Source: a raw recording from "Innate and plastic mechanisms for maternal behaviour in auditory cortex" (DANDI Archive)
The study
Mouse pups away from the nest emit ultrasonic distress calls, and virgin females can learn to retrieve them while co-housed with a mother and litter. The authors imaged calcium in excitatory or inhibitory neurons of the auditory cortex of female mice during pure tones, recorded pup calls and tempo-morphed calls, to ask how much of the cortex's sensitivity to pup calls is innate and how experience and oxytocin shape it.

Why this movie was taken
It is one of many recordings made at successive stages of co-housing, and was not chosen for what it shows. Mouse NV43 (C57BL/6) is a virgin female, tested for retrieval every 12 h, still classed as naive and imaged 24 h before her first retrieval. Pure tones in half-octave steps were played; sound times are not stored. In vivo two-photon imaging of a calcium indicator (type not recorded) in excitatory neurons; a cell brightens as calcium rises with firing. One grey panel, 232 frames about 0.256 s apart (0-59.14 s), an excerpt (raw frames 399-632 of 1450). Running mean of 3 frames (0.8 s), light smoothing, fixed contrast; no motion or bleaching correction. Scale not recorded; picture may be rotated or mirrored.

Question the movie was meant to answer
Which excitatory neurons, if any, change in calcium signal during the tone session, when, and how do cells differ?

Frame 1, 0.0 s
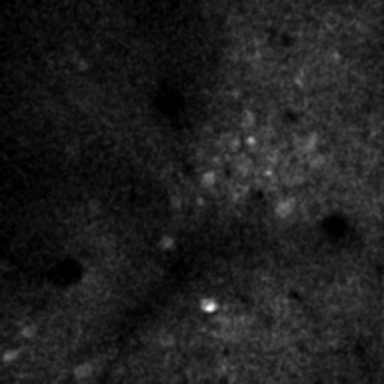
This is a patch of auditory cortex in a living virgin female mouse, where excitatory neurons sit in dense neuropil threaded by blood vessels. In auditory cortex generally, tones reach such cells through thalamic and local inputs while inhibitory neurons narrow the response. Spikes open voltage-gated calcium channels, and the indicator brightens within a fraction of a second, then fades more slowly as calcium is pumped out. Half-octave tones should therefore recruit different, often sparse and unreliable, sets of cells. Here they probe tuning before this female has ever retrieved a pup, a baseline for later change.

At this moment most of the population is quiet or only weakly labelled: a few dim cell bodies stand just above the neuropil haze, gathered in a loose cluster. One compact cell well apart from that cluster is much brighter, and two small spots within the cluster also stand out. A single frame cannot tell whether these are firing or simply hold more indicator, or are overfilled; a rise and decay would decide. The round dark gaps and the broad dark band are probably vessels, which carry no indicator and, where they lie above the plane, shade the tissue beneath.

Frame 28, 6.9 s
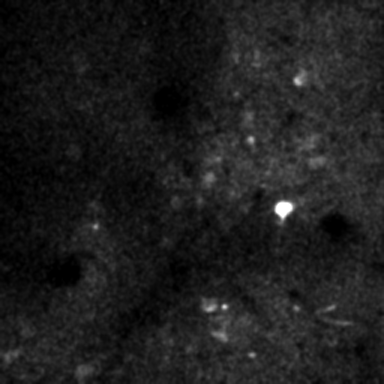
One excitatory neuron beside a vessel fires in two separate episodes, most likely as bursts. Barely above the neuropil at first, it shows a paler centre at 0.8 s, as expected if the indicator is kept out of the nucleus, and is clipped from about 1.3 s. A short stalk and a longer oblique process light with it, probably proximal dendrites, and the oblique one fades within about a second. The soma peaks near 1.8 s, fades over the next three seconds as calcium is cleared, and flares again from 5.6 s before reaching its starting level.

That second flare follows a faint, broad brightening of the neuropil across the dark band, around the compact cell, which gains about a sixth between 4.6 and 5.6 s. The same neuropil was raised at 0.3 s, just before the first burst. Two such pairings about 5 s apart would fit a repeated sound driving local axons and dendrites and then this cell, though chance is not excluded.

The compact cell dims by half by 5.6 s, so part of its first signal was decaying calcium, and turns up again by 6.9 s. A cell on the far side of the cluster, several small spots and two thin neurites join only from about 6.4 s, roughly a second after the vessel-side cell, so one synchronous event does not explain them. Most neighbours stay quiet.

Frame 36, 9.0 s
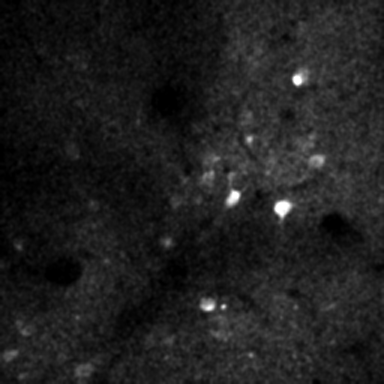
A second excitatory neuron, on the cluster's edge near the vessel-side cell, begins to fire about two seconds after that neighbour's flare began. It is barely visible at 7.7 s, dim at 7.9 s and intense by 8.7 s, with thin processes lighting alongside the soma that are probably proximal dendrites filled with calcium by the same burst. The vessel-side cell loses a little brightness by 8.4 s and then climbs again by 9.0 s, so it probably fires afresh rather than simply holding its level.

Across the dark band, the compact cell rises about as strongly, from 6.9 to 7.9 s, together with a pinpoint spot beside it that clears from about 8.2 s. The cell on the far side of the cluster climbs until about 7.7 s and holds, while a ring-shaped neuron brightens more slowly and modestly from 8.4 s, its dark centre fitting a nucleus without indicator. These staggered onsets argue against one shared tone driving everything at once; variable latencies, successive sounds or spontaneous firing fit better.

The two thin neurites fade after 7.7 s, as brief calcium in fine branches would. A dark, capillary-like line emerges as well, so a small focus shift may contribute, though it would not explain the abrupt, isolated rise of the new cell.

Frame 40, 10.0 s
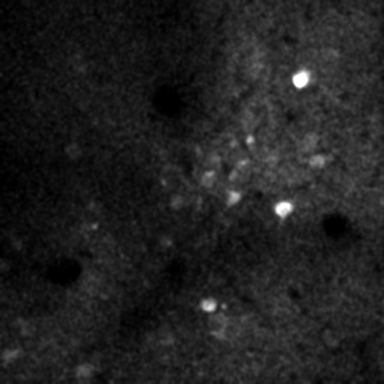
The second neuron, on the cluster's edge, has stopped firing or nearly so. Its soma loses about half its rise between 9.0 and 10.0 s, and its thin processes fade with it, as expected when a short burst ends and calcium is cleared. The vessel-side cell, which had brightened again to about 9.2 s, declines much less: a slightly paler centre returns by 10.0 s, suggesting that its own firing is easing. The pinpoint spot beside the compact cell also clears to near background, a decay of about a second and a half.

The neuron on the far side of the cluster does the opposite. At 9.2 s it is a bright core beside a dimmer body; from 9.5 s the brightness spreads across that body, which is nearly filled by 10.0 s. Renewed spiking is probable, though the core and body could be two overlapping cells, the second now firing.

At 10.0 s the cluster's neuropil begins to brighten and a small spot deep within it starts to light. This comes about 5 s after the neuropil across the dark band last rose, so another sound may be arriving. The large vessels stay dark and in place, so a focus change alone would not easily do this.

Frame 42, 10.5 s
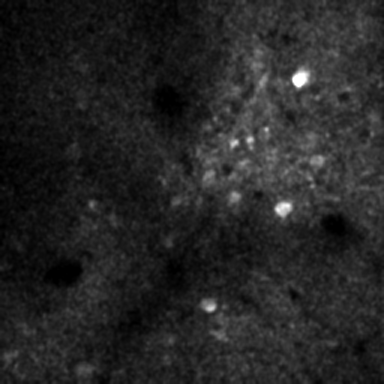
The cluster's neuropil responds together: its haze gains about a third between 9.7 and 10.5 s, and two or three small spots and an oblique, dendrite-like process light within the same half second. Shared input to axons and dendrites, as a tone would deliver, is the best explanation. The rise comes about 5 s after the neuropil across the dark band rose, and that earlier area takes little part now, so the two moments engage different territory, as tones of different frequency could. Almost every patch of the cluster brightens and the large vessels remain black, so although vessel outlines change slightly and focus may add detail, it would not easily brighten the tissue this broadly.

A cell far from the cluster, across the darker tissue, starts to rise with it.

The second neuron, on the cluster's edge, keeps clearing calcium, and the vessel-side cell falls a little faster, its paler centre becoming clearer; neither joins the response. The spot beside the compact cell is back near background, completing its own decay. The body beside the far-side core peaks at about 10.2 s and then eases while the core stays clipped, so it may be a separate cell whose brief rise is ending.

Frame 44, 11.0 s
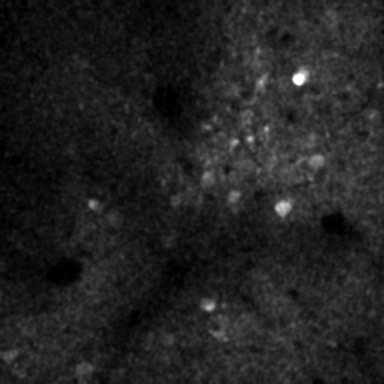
The cluster's neuropil response has peaked and is clearing. The haze has lost about half of its gain by 11.0 s, and the paired small spots dim from their 10.5 s peak, while the oblique process peaks slightly later, near 10.8 s, and only then begins to fall. A fast common rise with unequal decays fits calcium in different axons and dendrites better than a single focus change, although the dark gaps and vessel outlines do change slightly.

A small cell far from the cluster, across the darker tissue, rises with it. It starts near 10.2 s and more than doubles by 11.0 s, so this soma probably took part in the same response, with its peak about half a second behind the neuropil's.

The vessel-side neuron does not join. Its soma falls steadily from near-white to grey between 10.5 and 11.0 s while keeping its outline, as expected if spiking has slowed or stopped and pumps are clearing calcium. The neuron on the far side of the cluster keeps a saturated core, so a decay there could be hidden, while its dimmer shoulder weakens on its own time course.

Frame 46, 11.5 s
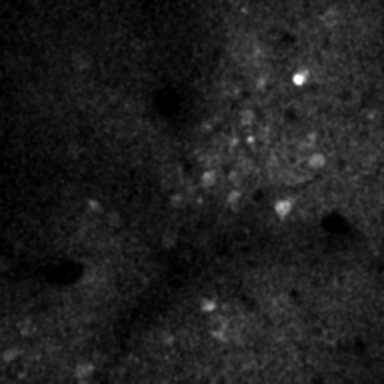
The population is settling after the shared neuropil response. The cluster's haze is back at its earlier level by 11.5 s, about 1.5 s after it began to rise, and the oblique process and small spots fade with it over a similar time. This complete rise and return is what brief synaptic and dendritic calcium would give, and it supports the reading of a real, shared input. A dark, capillary-like line sharpens and a vessel outline lengthens, so small focus changes probably exaggerate the fading without causing it.

The small cell far from the cluster, across the darker tissue, dims steadily over both frames. Its rise now has an onset with the neuropil, a peak near 11.0 s and a fall, so it was probably a real, brief calcium event in that soma.

The vessel-side neuron continues its slow calcium clearance: its soma loses a little more brightness by 11.5 s and shows a mottled interior and tapered, pyramid-like outline, with no sign of a second rise. The fall is slower than in the previous half second, as expected late in a decay. The far-side neuron's core is only now leaving saturation while its shoulder shrinks, so its firing is probably ending.

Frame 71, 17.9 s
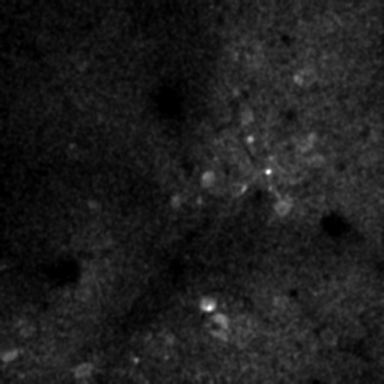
Activity passes from the earlier responders to a different neuron. The far-side neuron's saturated core dims steadily to near the neuropil by 17.9 s, so its brightness was largely decaying calcium, not fixed label. A separate rounded body beside the core at 14.8 s supports two overlapping structures. The vessel-side neuron also clears, leaving a dim ring around its probable nucleus.

Across the dark band, a neuron next to the compact cell lights abruptly at 15.9 s, along with a long, thin process, probably a dendrite filled by the same burst. The process is gone by 16.9 s, and the soma fades to a crescent by 17.9 s, as the compact cell brightens. That sequence again argues against one synchronous response, though tone times are unknown.

A spot flares on the edge of one cluster cell at 14.8 s, then fades. At 17.9 s, another spot appears with a thin, beaded process reaching toward the vessel-side soma, which stays dim. This could be local dendritic or axonal calcium, but a capillary-like line sharpening nearby makes a focus shift possible.

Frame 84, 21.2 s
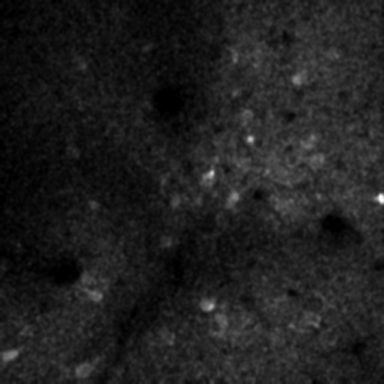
A new excitatory neuron fires at the edge of the field, beyond the vessel near the cluster. It is absent at 19.5 s, faint at 20.2 s and intense by 20.7 s, when a thin process runs from it into the tissue, probably a dendrite filled by the same burst. By 21.2 s the soma is still bright but the process has faded, as expected if thin neurites clear calcium faster. The frame cuts off the cell, but its neighbours barely move.

It has company. The second neuron, on the cluster's edge, rises again from about 19.5 s to half its earlier strength. From 20.5 s a small soma beside the vessel on the opposite side of the dark band and a ring-shaped cell far across the tissue both brighten, and the other edge neuron, across the dark band, had already begun a modest rise that peaked near 20.2 s. These different onsets within two seconds fit loosely related firing better than a focus change, since the rises are large and local.

The neuron beside the compact cell keeps clearing, leaving a dim ring. The spot near the vessel-side soma fades over about two seconds, and its beaded process is gone by 18.4 s without that soma firing. A pair of spots farther off peaks near 18.9 s and is gone by 20.2 s, consistent with brief neurite calcium. A spot on one cluster cell's edge peaks near 20.0 s.

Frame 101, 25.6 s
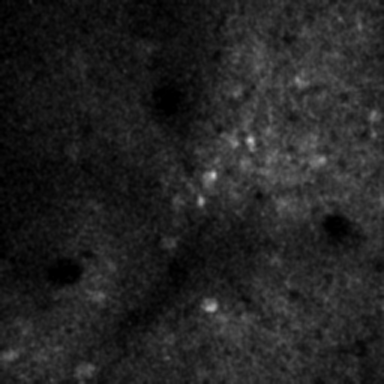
The cluster's neuropil responds together again. From 25.1 to 25.6 s its haze gains about a quarter, and the small spots, the oblique process area and a spot near the cluster's edge light with it, as in the response near 10.5 s. That one was slightly larger; this one also reaches the tissue beyond the dark band. The return of a similar pattern about 15 s later, three times the 5 s spacing seen before, makes repeated sound-driven input to axons and dendrites the best explanation. Vessel outlines change and the image moves slightly, so focus may add detail, but the vessel interiors stay dark while tissue brightens nearly everywhere around them.

Before this, the edge neuron beyond the vessel ends its burst: still intense at 22.0 s, it is dim by 22.8 s and nearly lost by 23.6 s, as calcium is cleared. The far-side neuron shows a weaker second rise, peaking near 22.3 s along one side as if around an unlabelled nucleus, then dims. The small soma beside the vessel across the dark band also peaks near 21.8 s and clears, and a rounded soma deeper in the cluster rises modestly by 23.3 s. Unequal, staggered somatic responses like these suggest independent firing or different tuning.

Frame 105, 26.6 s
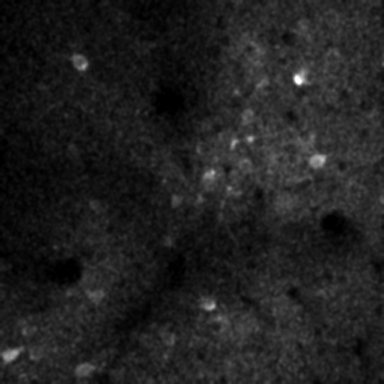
Several widely separated excitatory neurons now brighten almost together, about a second after the cluster's neuropil began to rise. The bright-core structure on the cluster's far side goes from dim to saturated between 26.1 and 26.6 s, with its dimmer shoulder still distinct. A rounded soma within the cluster's tissue and another at the field's edge, across the dark band, climb over the same half second. In the dim tissue beyond the large round vessel, a ring-shaped neuron with a probable nuclear gap is undetectable at 26.1 s, faint at 26.4 s and clear at 26.6 s. A common sound that first loads axons and dendrites and then drives a few somata could produce this order, though the delay is long for a direct response and the running mean blurs exact onsets; recurrent activity or chance remain possible.

Meanwhile the neuropil haze and its threads fade from a peak near 25.9 s, a rise and decay of about a second and a half like the one near 10.5 s. That is the time course of calcium in fine processes. A vessel outline shifts a little, so refocusing may help reveal some somata, but it would not saturate one core while steady landmarks hold their brightness.

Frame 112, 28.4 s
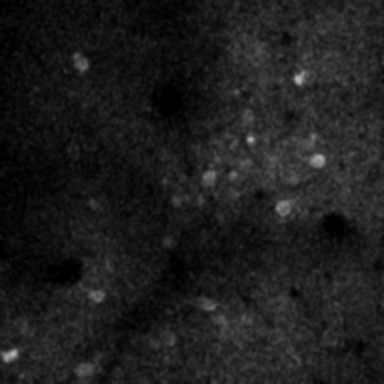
The near-synchronous group now separates, with cells clearing calcium at different rates. The bright core on the cluster's far side stays saturated to 27.1 s, drops by 27.6 s and then fades more gradually. The ring-shaped neuron beyond the large vessel also declines, while the rounded soma in the cluster's tissue holds its signal and the edge neuron across the dark band dims only late. These unequal decays strengthen the case for real firing, with some cells probably spiking for longer, but do not show that one tone drove them.

Meanwhile a neuron beside the vessel at the cluster's edge, possibly the earlier vessel-side cell, emerges from haze at 27.6 s into a distinct ring by 28.2 s and then holds. The dark centre fits an unlabelled nucleus. A small spot in the cluster vanishes and cell outlines change over the same period, so a focus shift could have revealed this soma and steepened the core's drop; a later decay would favour a calcium response.

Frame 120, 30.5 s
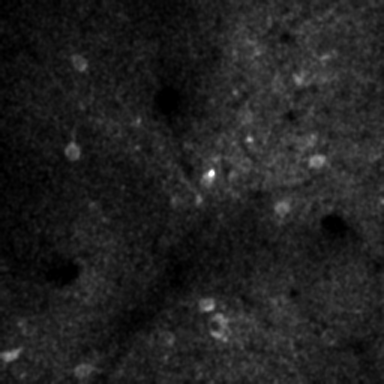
The vessel-side neuron now shows the decay that was missing: its soma brightens further between 28.7 and 29.4 s, with a short stalk, then falls by 30.5 s. That favours a real burst over refocusing alone, though a much weaker one than its first two.

Across the dark band, the neuron beside the compact cell, probably the one that fired near 15.9 s, lights again by 29.2 s with a thin process. The process fades quickly, while the soma resolves into a ring around its probable nucleus.

From about 30.2 s a wider set of signals starts together. A neuron in the dim tissue beyond the large round vessel goes from faint to distinct with a slender, probably dendritic stalk. A spot on a cluster cell's edge saturates while most of that cell stays dim, so it may be a neurite or another cell lying against it. The compact cell, the rounded soma in the cluster and a small spot at the cluster's margin turn upward too. This comes about 5 s after the neuropil rise near 25.3 s, again on the spacing seen earlier, so a sound is a plausible trigger.

The far-side core keeps fading. A small soma beside another vessel, brightest near 28.4 s, disappears by 30.5 s; it has flared and cleared before, so this is probably a calcium decay.

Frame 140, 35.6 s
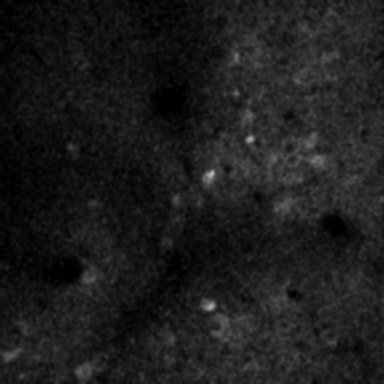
Around 31 s several separated excitatory neurons share a rise, then clear calcium at different rates. The rounded soma in the cluster's tissue nearly doubles by 31.5 s, along with the compact cell and, more modestly, the edge neuron across the dark band. The stalked neuron and the spot on the cluster cell are also near their peaks, and the surrounding neuropil brightens mildly. Because the whole set began within about half a second of 30.2 s, a common sound is plausible, although the mix of cells differs from the group near 26.5 s: the far-side neuron and the ring-shaped neuron beyond the vessel, which fired then, only keep fading now. Different cells joining on different occasions could reflect another frequency or the trial-to-trial variability known in auditory cortex (PMC12685297).

The stalk is gone by 32.3 s while its soma fades more gradually, fitting faster clearance in a thin dendrite. The rounded soma is near its starting level by 35.6 s, and the compact cell, after a second small rise near 34 s, is still visible.

Brief, local signals follow: a spot within the cluster near 32.0 s, then a forked process near its outer margin at 33.8 s, which had flared once before near 15.4 s. Both fade without an obvious lit soma, as in neurite calcium. The small soma beside a vessel re-emerges weakly.

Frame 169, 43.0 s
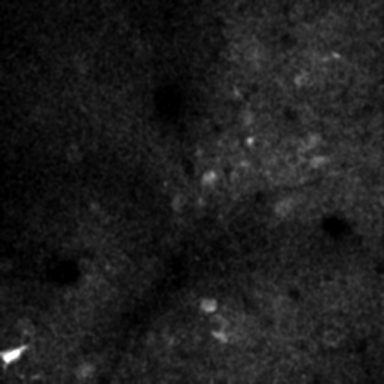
Firing passes through several excitatory neurons in turn. By 36.9 s the vessel-side neuron itself brightens modestly, to well below its early bursts, and clears over about two seconds; the second neuron, on the cluster's edge, follows by 37.6 s, along with a spot between them. The image moves briefly at this point, so their exact sizes are uncertain, but the rises last longer than the movement. By 39.2 s a wedge-shaped body against the ring-shaped neuron saturates, then fades; it may be that neuron's process or another cell. The compact cell starts within a few frames of it, peaks near 40.2 s and dims by 43.0 s. Finally the edge neuron across the dark band goes from dim at 41.5 s to intense by 42.8 s, its tapered process filled too, the strongest burst I have seen from it.

Activity beside the compact cell has now preceded its rise near 16, 29 and 39 s, by about 1.8, 1.5 and 0.7 s. These delays are long and variable for direct synaptic drive, and the compact cell has also risen several times without its neighbour, so chance is likelier than a fixed sequence.

The spot on a cluster cell's edge flares again by about 41 s, and another in the outer cluster peaks at 41.7 s, leaving a thin process, probably a neurite.

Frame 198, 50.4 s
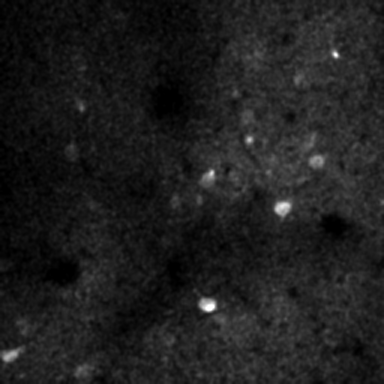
The neuropil across the dark band, around the compact cell, brightens broadly by about a seventh between 45.6 and 46.3 s, in nearly the same pattern as near 5.4 s. About half a second later the vessel-side neuron fires its strongest burst of this stretch, as it did after the earlier rise. Its faint outline becomes a ring with a short stalk at 46.6 s, then the soma saturates by about 47.4 s, its paler centre is lost and thin, probably dendritic processes light. These fade by 49.2 s, while the soma declines slowly as calcium is cleared. Repetition of the same pairing makes a shared, probably tone-driven input more likely than chance or refocusing.

A spot at the cluster's margin flares first, at 46.3 s. A small spot in the outer cluster rises with the vessel-side cell, and the compact cell, nearly lost at 46.6 s, follows from 47.1 s. It rises again near 50 s, so it is probably spiking again. Its ring-shaped neighbour stays dim beforehand, weakening any pattern of neighbour first.

Between 47.9 and 49.2 s a small body beyond the large round vessel and the spot on a cluster cell's edge flare, then fade unequally, while the edge neuron across the dark band dips, rises again near 46.6 s and then clears. This later wave falls between the regular rises, so spontaneous or recurrent firing fits it better.

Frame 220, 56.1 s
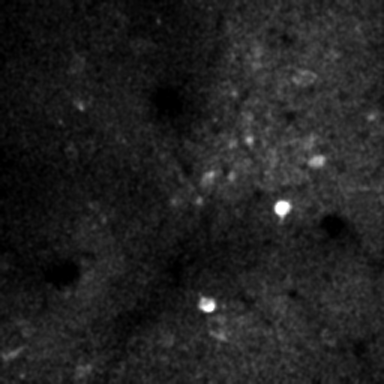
The vessel-side neuron fires again before clearing its previous burst, once more just after the neuropil across the dark band rises. That neuropil gains a little from 51.0 to 51.5 s, about 5 s after its last rise. The soma is still dimming at 51.5 s, then saturates by 52.2 s, and both its stalk and a finer process on the opposite side, probably dendrites, light with it. The finer process fades by 55.0-56.1 s, while the soma stays saturated and shrinks only slightly. That fits faster clearance in a thin neurite, though clipping hides whether the soma's firing has stopped.

The compact cell does the reverse at first, decaying to about 53.3 s, then rising again by 55.0 s. A cluster neuron near the vessel-side cell, the spot on a cluster cell's edge and a small body beyond the large vessel also brighten around 54-55 s. This loose group falls between the regular rises, so it is a weaker candidate for a common sound. The small body fades first, losing most of its gain by 56.1 s.

The edge neuron across the dark band clears to a thin, process-like remnant. A ring-shaped outer-cluster profile emerges by 55-56 s; without a decay, refocusing remains as likely as firing. At 56.1 s the cluster's haze begins to lift.

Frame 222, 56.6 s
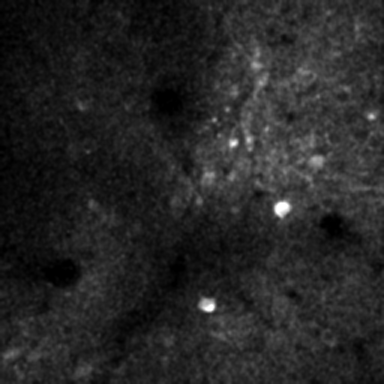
The cluster's neuropil responds together for a third time. Its haze gains about a third between 55.8 and 56.6 s, while a long, winding, beaded process, probably a dendrite or axon, emerges and one of the paired small spots more than triples from its resting level. The pattern closely repeats the one near 10.5 s and resembles the one near 25.6 s, and the intervals, about 15 and 31 s, are three and six times the 5 s spacing. Recurring sound-driven input to the same axons and dendrites is therefore the best explanation. The largest vessels barely change, so a slight focus shift may sharpen the threads without causing the rise. No soma visibly starts firing with it, so local input or out-of-plane cells could supply the calcium.

The ring-shaped outer-cluster profile loses its outline in the brighter haze. The vessel-side soma does not burst with this response, although it did after each rise across the dark band, which suggests it prefers one kind of input; it is falling slowly from saturation as its stalk shortens. The cluster neuron near it dims slightly, and the compact cell fades modestly.

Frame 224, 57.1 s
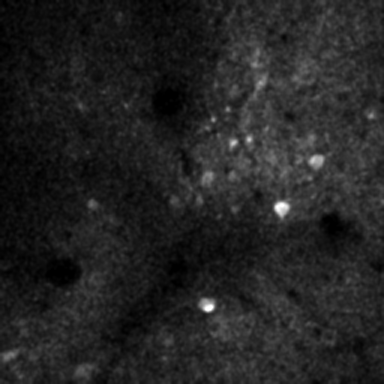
The cluster's neuropil is clearing its calcium. The winding, beaded process, its neighbouring threads and the haze all fade from a peak at 56.6 to 57.1 s, the haze losing about 40% of its gain, and the bright spot beside the process falls with them. This matches the decay that followed the earlier responses, so the fading is mainly calcium leaving fine axons and dendrites. A dark, capillary-like line sharpens, so a small change of focus probably accompanies it.

Two somata rise as the neuropil falls. The small cell far from the cluster, across the darker tissue, climbs to a peak at about 57.1 s, as it did half a second after the neuropil response near 10.5 s. The cluster neuron near the vessel-side cell regains brightness and a crisp edge, about a second after the neuropil's onset, the delay it showed near 26.6 s. Both could be late somatic responses to the same input, although a better-centred focus could help the second.

The vessel-side neuron shows a slightly greyer, tapered, pyramid-like soma, so its calcium is finally falling from the clipped level. The small body beyond the large vessel keeps fading from its peak near 54.5 s. The compact cell dims only a little.

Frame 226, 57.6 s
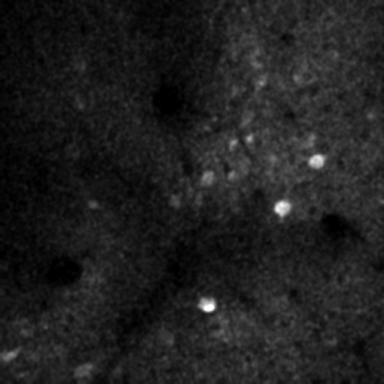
The shared neuropil response is almost over, while a few excitatory neurons still hold raised calcium. The haze is nearly back to its earlier level by 57.6 s, about 1.5 s after it began to rise, and the oblique, dendrite-like process and faint spots sink with it, a full rise and decay as in the two earlier responses. A dark, capillary-like line sharpens beside the paired spots and the vessel near the vessel-side cell lengthens, so some of the final loss may be focal.

The cluster neuron near the vessel-side cell brightens by about a fifth over this half second and rounds out, reaching its highest level of this bout. A late somatic response, as near 26.6 s, explains this well, although a better-centred soma could add to it.

The vessel-side soma turns rounder and slightly mottled and has left the clipped level, so its calcium is easing, with a changing outline that shows focus contributes. The compact cell recovers slightly, with a fuller shoulder. The small cell far from the cluster starts to dim, and the small body beyond the large vessel is close to its resting level, which gives its earlier rise near 54 s a complete decay and makes it a real calcium event.

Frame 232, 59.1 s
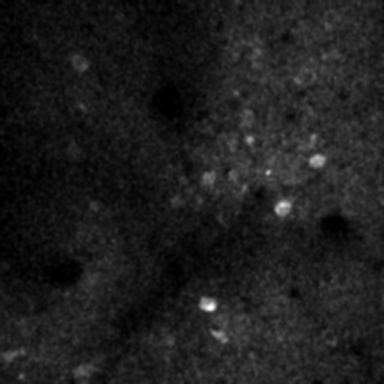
Calcium clearance now shows in the long-active neurons while other structures light up. The vessel-side soma falls from near-clipped brightness to a mottled, greyer profile by 59.1 s, and the cluster neuron near it dims in parallel, so spiking in both has probably slowed or stopped.

Around 58.4-58.6 s three signals rise nearly together: a pinpoint spot in the cluster, the wedge-shaped body beside the compact cell, and a ring-shaped neuron beyond the large round vessel, probably the one seen near 26 s but much weaker. They start more than two seconds after the last neuropil response began, and the neuropil itself stays flat, so unlike that response they look like loosely timed or spontaneous firing. The spot peaks by 58.9 s and starts to fade, fitting brief calcium in a neurite. The wedge and the ring still hold as the recording ends, so neither has shown a decay. A capillary-like line vanishes and a vessel outline shortens over the same period, so refocusing may reveal the ring and exaggerate the dimming.

The wedge brightens while the compact cell fades slightly, further weakening any fixed neighbour-first order.

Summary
Excitatory auditory cortex neurons combine tone-driven input, inhibition and spontaneous activity. Their spikes admit calcium, and pumps clear it over seconds. In this naive virgin female two layers of activity appear. The neuropil gave brief shared responses, each rising and clearing in about 1.5 s, with onsets on a spacing of about 5.1 s. They took two recurring forms: one in the cluster (near 10.5, 25.9 and 56.6 s), gaining a quarter to a third, and a weaker one across the dark band (near 0.3, 5.4, 46.3 and 51.5 s). A mixed group started near 30.2 s. Other expected moments showed little. On top of this, somatic firing was sparse and mostly staggered. The vessel-side neuron began strong bursts at about 0.8, 5.6, 46.6 and 51.7 s, each within about half a second of the neuropil rise across the dark band, with weaker rises near 29 and 37 s. A neighbour burst strongly near 8.7 s and weakly near 21.5 and 37.6 s. The far-side neuron was bright around 7-12 s and again at 26.6 s, with a small rise near 22 s. A rounded cluster soma rose near 27, 31.5, 55 and 57.6 s. A neuron beside the compact cell fired at 15.9 and 29.2 s, a neuron beyond the vessel near 21 s, and the edge neuron across the dark band near 27 and 43 s. The compact cell rose and fell repeatedly. Thin processes often faded before their somata, fitting faster clearance. Small focus shifts occur, but do not explain the shared neuropil responses.

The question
Partly answered. Several excitatory neurons clearly change: the vessel-side cell is dim at 0.0 s, bright at 11.0 s, near background at 26.6 s and bright again at 50.4 s. The far-side core is dim at 0.0 s, saturated at 11.0 s, bright at 26.6 s and weak at 50.4 s. The compact cell is bright at 0.0 and 50.4 s, weaker at 26.6 s. Some cells burst once, some repeat and some hold calcium for seconds, while most stay quiet. Sound times are not stored, but the regular spacing of the neuropil responses, which several other tone recordings of the series share, suggests a tone about every 5.1 s. On that reading the neuropil and the vessel-side cell are the best candidates for tone responses, and the two patterns probably mark different tones. Most other somatic onsets show no consistent timing relative to this spacing, so they may be spontaneous or variable. Frequencies, and so true tuning, cannot be read. Clipping, smoothing and small focus shifts also blur onsets and decays. Nothing here tests pup-call sensitivity or learning.

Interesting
1. The neuropil shows two recurring maps, one in the cluster and one across the dark band. They could reflect axons and dendrites tuned to different tones; thalamic axons in mouse auditory cortex are tonotopic overall though locally mixed (PMC5614559). I am fairly sure the patterns repeat and are largely calcium, since similar maps return while vessel interiors stay dark, and less sure that tones cause them. Logged tone times and frequencies with z-motion monitored would decide.

2. The vessel-side neuron burst after all four responses across the dark band and after none of the three in the cluster. It could be tuned to that tone; cells of mixed frequency preference lie side by side in this cortex (PMC7331716). My confidence is moderate, from only seven responses. Motion-corrected traces over the full recording, sorted by tone, would test it.

3. Spots and thin processes flare without an obvious lit soma, such as a pair near 18.9 s, a forked process at both 15.4 and 33.8 s, and a pinpoint at 58.9 s. They could be local dendritic calcium, axonal input or parts of out-of-plane cells. I am fairly sure most are calcium, given their brief rise, decay and repetition. Fast volumetric imaging of sparsely labelled cells could trace their source.

